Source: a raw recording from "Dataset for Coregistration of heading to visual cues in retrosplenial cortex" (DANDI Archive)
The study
Awake mice are head-fixed under a two-photon microscope inside an air-floated circular chamber with visual cues on its wall. A motor turns the chamber and the mouse walks along with the floor, so its heading relative to the cues changed while its head stays still. The authors ask how retrosplenial cortex aligns the sense of heading with visual landmarks.

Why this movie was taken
It is one of many recordings, across mice and cue conditions, collected to compare neural activity with heading; it was not chosen for what it shows. Male mouse SKKS100 (Slc17a7-Cre, TITL-GCaMP6s); excitatory cell bodies and neuropil in retrosplenial cortex express GCaMP6s, which brightens when a neuron fires. One greyscale fluorescence panel, 1.82 µm per pixel (about 690 µm across). 180 frames, 0.3 s apart, 0 to 53.7 s; each averages 3 raw frames, binned 2x2 and lightly smoothed, so faster changes are blurred. Fixed contrast; no motion or bleaching correction. It is an excerpt (raw frames 4958-5497 of 7550). Chamber still 0 to 3.8 s, then turning at about 19 degrees/s from 3.9 s to the end; back at the starting heading at 22.6 and 41.0 s. Whether the lights were on is not recorded.

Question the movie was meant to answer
Does activity of individual retrosplenial neurons vary with the mouse's heading relative to the chamber, and if so, how?

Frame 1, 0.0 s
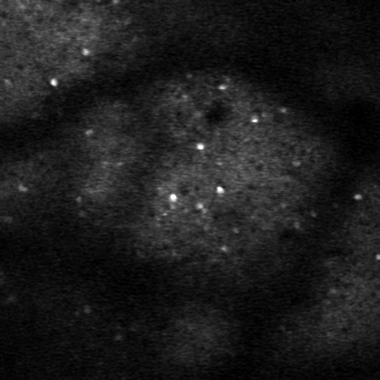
Retrosplenial cortex is at rest with respect to turning: the chamber is still, and a sparse set of excitatory neurons stands out from dim surrounding tissue. These cells carry GCaMP6s, which brightens when spikes open voltage-gated calcium channels and calcium binds the sensor, then fades over a second or so, so brightness is a slow trace of recent firing. About half a dozen compact, soma-sized bodies are bright, several of them clustered in the central patch, amid a diffuse glow from dendrites and axons too fine to resolve. Most neurons must be near baseline and merge with this neuropil. The broad dark bands are probably shadows of surface vessels, and the small dark holes probably capillaries or cells with little sensor, so darkness there does not mean silence.

In other work, retrosplenial cortex receives head-direction signals from anterior thalamus and visual input from visual cortex, and some of its neurons fire at preferred headings. Rotation will carry the mouse through all headings; a heading-tuned cell should brighten at the same heading on each turn, whereas a cell driven by movement or arousal need not. One frame cannot separate current firing from steadily high sensor or resting calcium, so the bright cells are only candidates.

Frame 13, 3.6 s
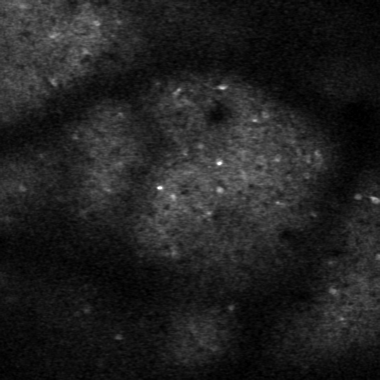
The set of active neurons turns over while the chamber is still, so a changing heading cannot be the cause. Most of the initially bright cells, including several in the central patch and one near the upper-left vessel shadow, lose their signal gradually over about 2 to 3 s. Their early brightness was therefore largely transient calcium, not fixed high sensor. Spiking has probably slowed or stopped while calcium is cleared and unbinds from GCaMP6s.

Meanwhile a previously faint central soma brightens from about 1.2 s, peaks near 2.4 s and then begins to dim. A smaller spot to its left comes on over the same period and stays bright, while a cell at the patch's upper edge stays bright throughout. By 3.6 s the neuropil is modestly brighter, which suggests increased input or local activity, perhaps from arousal or the mouse's own movement. Vessel shadows hold their positions, so a focus shift is unlikely. This turnover is the background against which heading tuning must be judged.

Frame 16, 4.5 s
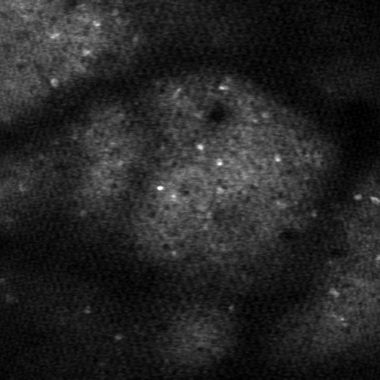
Around the start of turning a few retrosplenial neurons begin firing, but this recruitment was already under way while the chamber was still. A cell to the right of the patch centre starts to brighten at 3.6 s, before the turn at 3.9 s, and peaks at 4.2 s; the neuropil was also already rising and climbs further to 4.5 s. A soma just up and left of the central bright cell, one of the cells bright at the start of the movie, stays faint through 4.2 s and then doubles in brightness by 4.5 s. Such a step fits a short burst of spikes, because GCaMP6s rises faster than it decays. The central soma dims to 4.2 s and has just begun to recover at 4.5 s, and the small bright spot to its left persists.

Heading has moved only about 11 degrees, so these onsets could reflect heading, visual motion, walking, arousal, or the turnover already seen at rest. Vestibular input is an unlikely cause because the head stays still. The rise before turning favours arousal or the mouse's own movement for part of it. Only repetition at the same heading could favour tuning. Several cells beyond the upper-left vessel shadow also look brighter at 4.5 s, but one changes from a streak to a rounded body, so a slight tissue or focus shift may contribute there.

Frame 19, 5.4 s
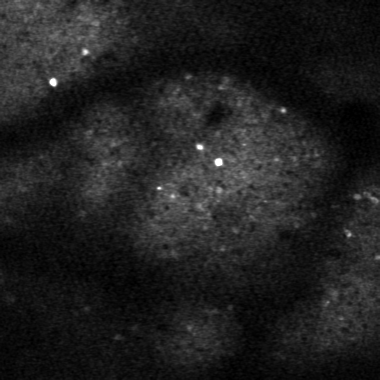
A few retrosplenial neurons are now firing strongly during the turn, while others fall back toward baseline. Between 4.5 and 4.8 s, a soma bordering the upper-left vessel shadow goes from faint to very bright, a second soma about 80 µm away and deeper in the same tissue brightens with it, and the dimming central soma brightens strongly again. All three, and the cell up and left of the central one, remain bright at 5.4 s. These fast onsets suggest bursts of spikes, and the plateau could be continued firing or slow GCaMP6s decay. Cells near the patch's upper-right border and in the far-right tissue come on at almost the same time, within one more frame, so the recruitment is nearly synchronous across separate tissue patches.

Meanwhile, the cell right of the patch centre fades, and the small left spot weakens. Heading has moved about 28 degrees. The central soma already rose and fell at one fixed heading, and the two vessel-shadow somata and the cell up and left of the central one were bright at the start of the movie, so heading alone cannot explain their activity. A shared change in movement or arousal is as good an account.

Fine texture and the dark hole change slightly, so tissue motion may contribute to weaker changes, but it is unlikely to explain the strong brightening of somata already visible in place.

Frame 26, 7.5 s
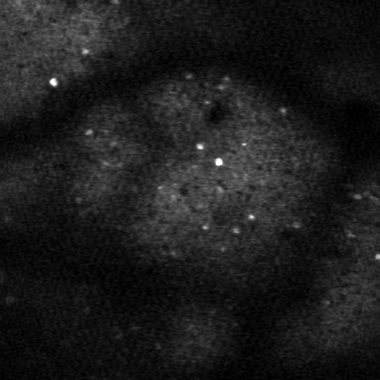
Activity is passing to a partly new set of retrosplenial neurons as heading moves from about 28 to 68 degrees. Along the lower part of the central patch, three somata emerge from the neuropil: a left-hand and a right-hand lower soma, and a third just above and to the right of that pair. The third is faintly visible by 5.7 s and is the brightest of them at 7.5 s; a fainter fourth lies nearer the patch's right border. A cell in the left lobe and one at the far-right edge also strengthen. These slower rises fit spikes adding calcium over a second or more, rather than one abrupt burst.

The small left spot and a cell in the far-right tissue fade, probably as firing slows and calcium clears. The central soma and the one by the upper-left vessel shadow stay bright for nearly 3 s after their onset, which favours continued firing, though display saturation could hide some decay.

Such a sequence could arise from different heading preferences, but spontaneous turnover remains possible until the same headings recur.

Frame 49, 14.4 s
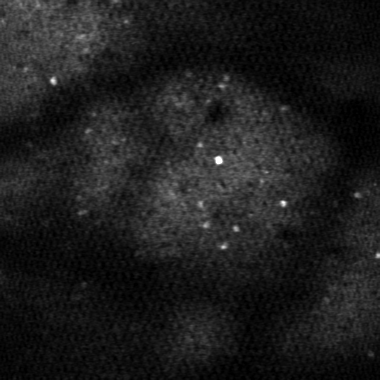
Retrosplenial activity keeps passing between neurons as heading moves from about 70 to 200 degrees, but individual cells follow different time courses. The soma just above the lower pair fades to about a third of its peak by 10.8 s, fitting a brief burst followed by calcium clearance. The right-hand lower soma holds to about 10.5 s, dims, and brightens again at 14.4 s (near 200 degrees). A soma at the patch's lower edge becomes prominent at 9.6 s (near 110 degrees), peaks at 12.9-13.2 s and then dims. A cell near the patch's right border emerges at 12.6 s and is bright from 13.2 s (near 180 degrees).

The central soma has now stayed bright for almost 10 s and some 185 degrees of turning, far longer than GCaMP6s decay from one burst. This strengthens the case for sustained firing and argues against narrow heading tuning, though clipping could hide modulation. Its neighbour up and left dims overall, with a brief recovery near 9.3 s.

Staggered peaks are what cells with different preferred headings would produce, but this first turn cannot separate them from spontaneous turnover. Several weaker cells flicker, perhaps partly from tissue motion.

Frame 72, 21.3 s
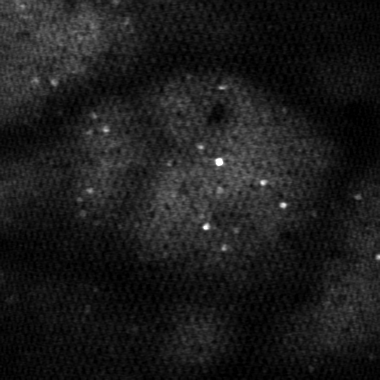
Retrosplenial activity moves through further neurons as heading advances from about 200 to 335 degrees, and some cells fire more than once within this first turn. The soma at the patch's lower edge brightens again near 16.8 s (about 250 degrees), having already peaked and partly dimmed around 115-200 degrees. The right-hand lower soma also has a second, stronger bout, bright from 14.7 to 18.9 s (about 205-290 degrees) and nearly gone by 21.3 s. Repeated bouts at different headings argue against a single narrow preference in these cells, though two preferred headings or movement-related drive remain possible.

As they fade, the left-hand lower soma and a cell right of the patch centre become bright by 20.1 s (about 310 degrees). The latter lies nearly 50 µm from the cell that was active at turn onset, which stays faint, so this is a new participant rather than a repeat. The right-border cell stays bright throughout and peaks near 19.8 s.

The cell by the upper-left vessel shadow dims after 14.4 s. The central soma stays bright, now across about 315 degrees of turning, as expected of tonic firing. A slight tissue shift may contribute to weaker changes in the left lobe.

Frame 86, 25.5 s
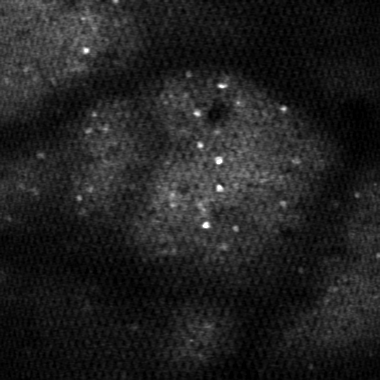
Retrosplenial cortex gives its first test of repetition as the mouse passes its starting heading and reaches about 55 degrees, and the result is mixed. Two cells that had been active late in the turn, one right of the patch centre and the right-border cell, fade steadily through the crossing. The different cell right of the patch centre that fired around the first turn's onset stays faint, so that onset does not recur. The soma below the central one brightens from 23.4 s and is strong by 24.0 s (about 27 degrees), a heading at which it was weak before.

Beyond the upper-left vessel shadow, the two somata that came on together at 11-17 degrees on the first turn now part company. The one deeper in the tissue reappears at 23.1 s (about 10 degrees) and is bright at 25.5 s, making it a candidate for heading tuning, but the one right at the shadow, the stronger responder before, stays near baseline. The central soma remains bright but dims a little after 24.6 s.

Between 24.9 and 25.5 s several somata and the neuropil brighten together. Arousal or movement could drive this, but the tissue also shifts by about 4 µm, so a focus change may contribute.

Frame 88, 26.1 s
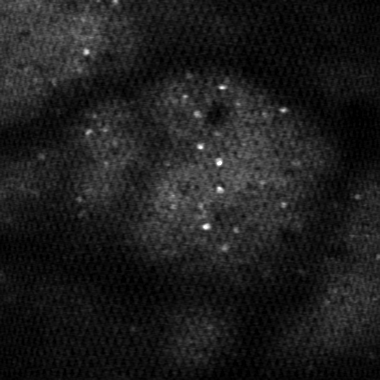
The brief joint brightening is subsiding, while the strongest retrosplenial neurons remain active as heading goes from about 55 to 66 degrees. A soma beside the dark hole dims steadily over both steps, and a cell at the lower end of the left lobe also weakens; the neuropil falls slightly. Slowed firing followed by calcium clearance would produce this decline. However, the tissue moves by another 2 to 3 µm, so some of the loss could come from a focus change.

The central soma, its neighbour up and left and the soma below it all stay bright. The candidate beyond the upper-left vessel shadow dims only modestly, and slow GCaMP6s decay could still be holding up its signal.

Near 68 degrees on the first turn, the soma just above the lower pair was the brightest of that group and the pair was modest. Now that soma is at background and the left-hand lower soma is far brighter than before; only the right-hand one is at a similar, modest level. The group is not repeating its earlier pattern.

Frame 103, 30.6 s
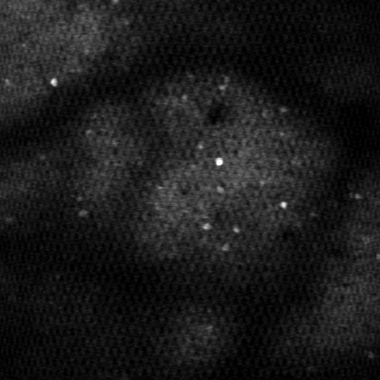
Retrosplenial activity is changing hands again as heading goes from about 66 to 152 degrees. The neighbour up and left of the central soma fades by 27.6 s and the soma below it by 29.1 s, probably as spiking slows and calcium clears. The right-hand lower soma and the lower-edge soma brighten abruptly at 27.9-28.2 s, then dim by 30.6 s. The right-border cell follows at 28.8-29.1 s (about 120 degrees) and stays bright; on the first turn it came on later, near 165-180 degrees. Several other cells and the neuropil brighten at 27.9-28.2 s during a tissue shift of 2 to 4 µm, so shared arousal or focus may contribute.

The lower-edge soma's onset near 105 degrees roughly matches its first-turn onset near 110, but this bout ends sooner, so its tuning remains tentative.

At the upper-left vessel shadow, the deeper candidate fades while the soma right at the border, silent earlier in this turn, turns on strongly at 28.8 s (about 119 degrees). Both fired at 11-17 degrees on the first turn, so the border soma has changed its timing. The central soma persists and even brightens, arguing further for sustained firing.

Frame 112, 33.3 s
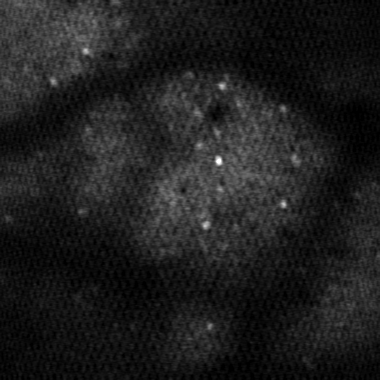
Retrosplenial activity is mostly winding down in the cells of the last bout while a few others take over, as heading goes from about 152 to 203 degrees. The right-hand lower soma and the lower-edge soma fade over about 2 s, consistent with slowed firing and calcium clearance. On the first turn, the right-hand soma was already dim by about 140 degrees, when on this turn it was still bright, and the lower-edge soma was then bright to about 180 degrees, so neither cell's timing has repeated closely.

A soma just above the left-hand lower one appears by 31.2 s (about 163 degrees) and fades over the next 2 s, probably a brief burst. The cell at the patch's upper edge brightens more gradually, while the border soma at the upper-left vessel shadow declines. The right-border cell stays strong until 33.0 s, so its activity spans at least 70 degrees and includes headings near 180-200 degrees at which it was bright on the first turn. The central soma persists.

At 33.3 s many somata change shape and faint ones emerge around the dark hole together as the tissue moves about 3 µm; this motion or a focus shift probably explains much of it, so these are not secure new onsets.

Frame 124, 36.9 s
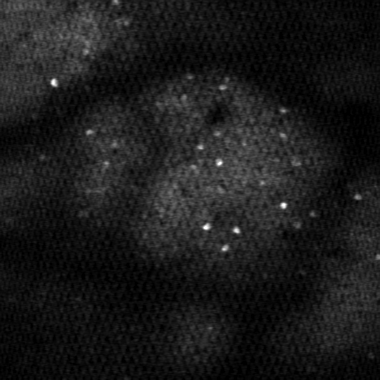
Two lower retrosplenial neurons give the clearest repeat so far as heading goes from about 205 to 275 degrees. The right-hand lower soma and the lower-edge soma emerge together at 33.6 s (about 209 degrees) and stay bright to 36.9 s. On the first turn the right-hand one came on at 200-206 degrees and stayed bright to about 290, and the lower-edge one was active near 250 degrees, so this bout supports a heading component, although both also fired elsewhere. The left-hand lower soma stays bright alongside them, well before its first-turn maximum near 310 degrees, so shared arousal or movement drive remains possible.

Many cells brighten at 33.6 s as the tissue shifts by 2 to 3 µm, so the exact onset is uncertain. The tissue is back by 34.2 s while the lower somata stay bright for more than 2 s longer, which favours real firing.

The soma right at the upper-left vessel shadow jumps to very bright by 35.7 s (about 250 degrees), while its neighbour fades. It fired near 119 degrees earlier this turn and was dim near 250 on the first, which argues against one narrow preference. The right-border cell strengthens again; the central soma dims slightly but persists.

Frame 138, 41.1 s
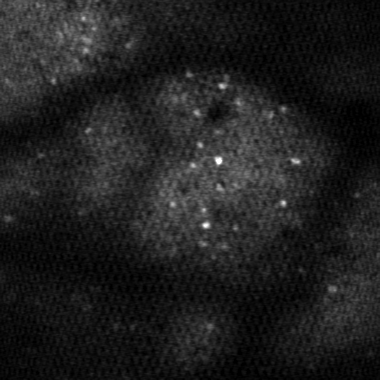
Two lower retrosplenial neurons stop firing on much the same part of the turn as before, strengthening the case for a heading component as heading goes from about 280 degrees to just past the start. The right-hand lower soma fades over about 2 s and is nearly dark by 39.0 s (about 320 degrees), as it was by 335 on the first turn; the lower-edge soma fades with it. The left-hand lower soma stays bright through 310 degrees, matching its first-turn activity there, though its long bout implies broad tuning at most.

The soma at the upper-left vessel shadow also fades, at a pace fitting calcium clearance, while the patch's upper-edge cell strengthens to about 40.5 s. The central soma recovers its brightness.

At 41.1 s many somata and the neuropil brighten together across separate tissue patches. Arousal or movement could drive this, but the tissue shifts a few micrometres, so focus may contribute; the timing at the starting heading is not evidence of tuning.

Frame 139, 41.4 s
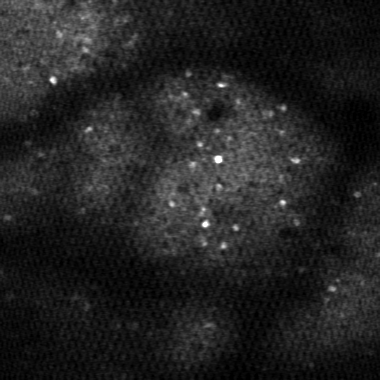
A few retrosplenial neurons fire again just past the starting heading, at about 8 degrees. The soma right at the upper-left vessel shadow goes from faint to very bright in one 0.3 s step, fitting a spike burst. It also fired at 11-17 degrees on the first turn but stayed near baseline here on the second, and it was strongly active near 119 and 250 degrees. Its deeper neighbour fired early on the first two turns but brightens only weakly now. Neither cell therefore gives a strong response on all three passes, and any tuning is not a single narrow peak.

The right-hand lower soma and lower-edge soma brighten together again, after fading near 320 degrees. Their joint return at several headings suggests shared input, perhaps arousal or movement, and weakens a purely heading-based account. The left-hand lower and central somata stay bright.

The tissue moves about 1 µm further from its position at 41.1 s, and fainter somata sharpen near the dark hole and at the far right, so focus probably explains part of their gain, but hardly the vessel-shadow jump.

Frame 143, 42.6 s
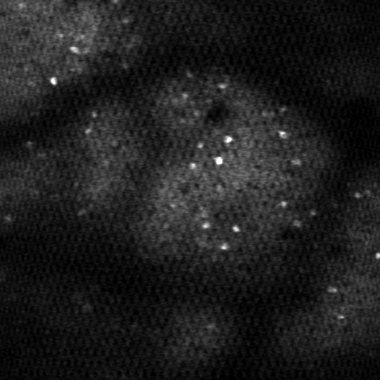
Firing passes to a different subset of retrosplenial neurons as heading goes from about 8 to 30 degrees, while much of the joint brightening at the crossing subsides. A soma just up and right of the central one, almost silent through the first two turns, goes from faint to very bright by 41.7 s (about 13 degrees) and stays bright, as a spike burst slowly read out by GCaMP6s would. A cell toward the patch's upper-right border strengthens over about 1 s, and one at the far-right edge also brightens. The upper-right cell is not the one that came on there early in the first turn: that cell lies about 45 µm away, and this one was silent then and fired near 125 and 250 degrees on the second turn. The far-right edge cell came on near 50 degrees on the first turn and near 10 degrees now. New recruitment therefore fits these frames better than heading repeats.

The left-hand lower soma now dims while its right-hand neighbour strengthens by 41.7 s and persists, so any shared drive is not controlling them in lockstep. The upper-edge cell fades. The vessel-shadow soma and central soma stay bright. A streak-like cell beyond the vessel shadow appears abruptly at 42.3 s during a slight tissue shift, so focus may contribute there.

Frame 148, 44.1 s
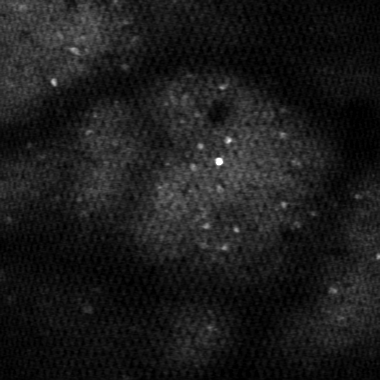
Retrosplenial firing enters a lull as heading goes from about 30 to 60 degrees: the cells recruited around the crossing wind down and no neuron clearly turns on to replace them. The cell near the patch's upper-right border fades from bright to faint over 1.5 s, and a soma just left of the central one falls to about half its brightness by 43.5 s. The small spot further left, active around the first turn's start, creeps up only slightly. The right-hand lower and lower-edge somata dim more gradually, the left-hand one mainly after 43.5 s. These slopes fit calcium clearing after spiking slows. The soma up and right of the central one and the vessel-shadow soma keep more of their signal, so they may still be firing at a lower rate.

On the first turn the lower pair was strengthening toward 68 degrees; here both weaken on approach to it, although they end at similar, modest levels. That counts mildly against a fixed heading response. A shared drop in arousal or movement drive could explain the joint decline. The central soma stays bright and sharp, so defocus is an unlikely sole cause, though clipping could hide a small loss.

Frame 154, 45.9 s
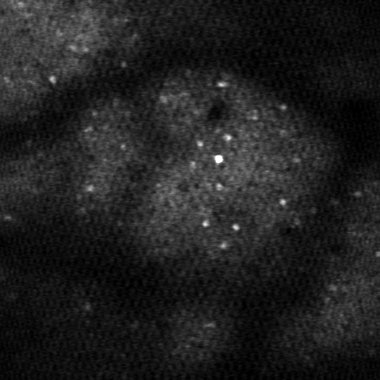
The lull ends as retrosplenial firing resumes in cells that were recently active, with heading going from about 60 to 93 degrees. The neighbour up and left of the central soma turns on first, rising from weak at 44.7 s to clearly bright by 45.3 s (about 82 degrees). That speed fits a short spike burst. This soma was fading by about 95 degrees on the second turn, so the timing repeats only loosely. The left-hand lower soma strengthens over the same steps, and its right-hand neighbour follows by 45.9 s. Both were clear near 68 degrees on the first turn, so their return softens my earlier argument against a heading component, although shared arousal or movement remains possible.

The right-border cell is also brighter at 45.9 s, and somata emerge in the left lobe and near the patch's upper border. However, the tissue shifts about 5 µm by then, so focus may contribute to these late gains. The central soma stays bright.

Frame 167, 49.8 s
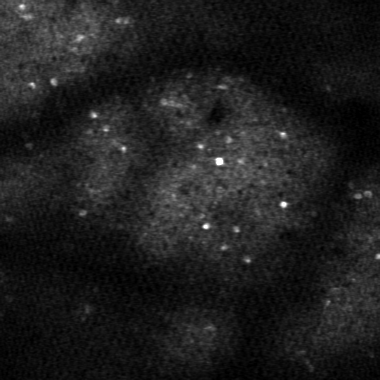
Retrosplenial firing moves to another set of neurons as heading goes from about 95 to 170 degrees, and one handover resembles an earlier turn. The right-border cell brightens sharply by 47.1 s (about 118 degrees) and stays strong to 49.8 s. On the second turn it came on near 120 degrees and held past 170, and on the first it came on near 165-180 and stayed on; on all three it was low somewhere in the 50-100 degree range. It is now a better candidate for a broad heading component, although its onset varies and it was also active at other headings. A soma below the patch's lower edge emerges between 48.3 and 49.8 s (about 140-170 degrees). It was at background at these headings on both earlier turns, so it is newly recruited rather than a repeat.

The right-hand lower and lower-edge somata fade together over 2 to 3 s, fitting calcium clearance, while the left-hand one stays bright. The soma up and right of the central one also declines. A left-lobe cell turns on by 48.6 s, and another beyond the vessel shadow by 49.8 s. The tissue drifts about a micrometre, so focus may affect weaker gains. The central soma persists.

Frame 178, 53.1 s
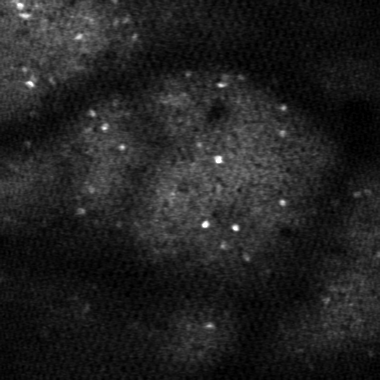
The right-hand lower retrosplenial neuron strengthens again as heading goes from about 170 to 237 degrees, giving its third bout in a similar part of the turn. It stays at a moderate level to 52.8 s, then jumps by about half at 53.1 s (about 237 degrees); earlier bouts spanned roughly 205-290 degrees. This adds to the case for a heading component, though the cell also fires elsewhere, and the jump falls on a joint brightening of many cells. Its rises on the second turn and at the last crossing also came with such events, so shared drive may set when it fires. The lower-edge soma rises only slightly and stays faint, whereas it was active here on both previous turns, so the pairing is not obligatory and its own repeat fails here.

The left-hand lower soma dips near 51.0 s and then recovers. The right-border cell holds to about 51.6 s and then weakens, while the central soma's neighbour up and left fades steadily, both fitting calcium clearance after slower firing. In the left lobe, one cell dims as another brightens by 51.0 s.

At 53.1 s cells at the upper edge, beyond the vessel shadow and elsewhere brighten together while the tissue moves 2 to 3 µm; arousal, movement or focus may contribute. The central soma persists.

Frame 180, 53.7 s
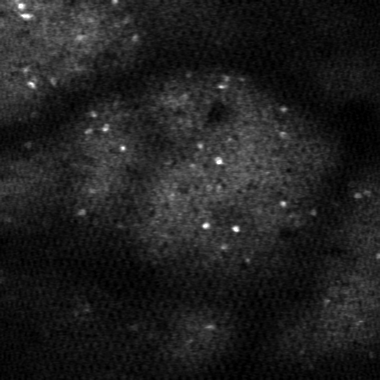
The right-hand lower retrosplenial neuron keeps firing, or at least keeps its calcium high, as heading goes from about 235 to 248 degrees, staying within the range of its earlier bouts. The lower-edge soma remains faint, so its repeat still fails. The left-hand lower and central somata stay bright, each losing a little.

The joint brightening at 53.1 s does not build: the upper-edge cell and one beyond the vessel shadow weaken. The neighbour up and left of the central soma rises slightly, and faint cells emerge in the left lobe and outside the right-border cell. The tissue moves about 2 µm and some somata change shape, so focus probably explains part of this.

Over nearly three turns, the right-hand lower neuron and perhaps the right-border cell suggest a broad heading component, while the central soma looks tonic. With so few passes and activity also appearing at other headings, tuning is suggested but not established.

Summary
Excitatory neurons in retrosplenial cortex fire in sparse bouts that pass from cell to cell. Spikes let in calcium, GCaMP6s brightens, and the signal fades over a second or so as calcium clears. Turnover was already under way with the chamber still: from 0 to 3.6 s most initially bright cells faded while the central soma rose and began to dim. Neuropil and one cell right of the patch centre were rising by 3.6 s, just before turning began at 3.9 s; several somata in separate patches then came on almost together at 4.5-5.1 s, and staggered bouts followed through nearly three turns. The right-hand lower and lower-edge somata often fired together, as at 33.6-36.9 s and 41.4 s. A lull near 44 s ended by 45.9 s. The central soma stayed bright from 4.8 s to the end. Joint brightenings at 25.5, 27.9-28.2, 33.6, 41.1-41.4, 45.9 and 53.1 s came with tissue shifts of about 2-5 µm, so they probably mix shared drive, such as arousal or movement, with focus changes.

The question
Partly. The best evidence is the right-hand lower soma: it came on at 200-206 degrees on turn one (14.4-14.7 s) and 209 on turn two (33.6 s) and strengthened at 237 on turn three (53.1 s), and its activity profile against heading was the most alike across turns of about 40 cells measured. It fired elsewhere too (28.2 and 41.4 s), and most of its abrupt rises fell on joint brightenings. With so many cells compared over fewer than three turns, chance is not excluded. The right-border soma was bright near 180-230 degrees on every turn and low within 50-100 degrees, suggesting broad tuning, but its onset moved from about 165-180 to 120 degrees. Others do not repeat: the soma right at the upper-left vessel shadow fired just past the starting heading on turns one and three but not two, and was very bright near 250 degrees at 35.7 s but faint there at 53.7 s. Variation is clear; dependence on heading is not established.

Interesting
1. The central soma is dim at 0 s, yet bright for about 49 s of turning. In other work most mouse retrosplenial neurons are modulated by turning speed and about half by running speed, with roughly a tenth classed as head-direction cells (PMC8823706). The head is still here, so visual motion or walking is likelier than vestibular input. It dips at 25-28 and 36-38 s, not at the same headings on other turns. I am fairly sure the signal is sustained, but unsure of its cause; clipping hides the true modulation. Stopping and reversing the chamber, with unclipped traces, would test this.

2. The right-hand lower and lower-edge somata repeatedly fire together, but separate at 53.1-53.7 s, when only the former is bright. They may share an input that is gated differently in each cell. I am moderately confident of the pairing. Correlations over the full recording, with heading and running regressed out, would test it; paired recordings or input tracing could then identify a shared source.

3. Neuropil and separate somata brighten together at 25.5 and 41.1-41.4 s. The right-hand lower soma outlasts the displacement at 33.6 s, and a similar shift at 9.0 s brought less joint brightening, which favours some real shared activity; in another recording of this mouse joint rises occurred with shifts under 1 µm. Confidence is moderate to low. Motion correction, a calcium-insensitive reference signal and pupil and running measurements would separate the explanations.

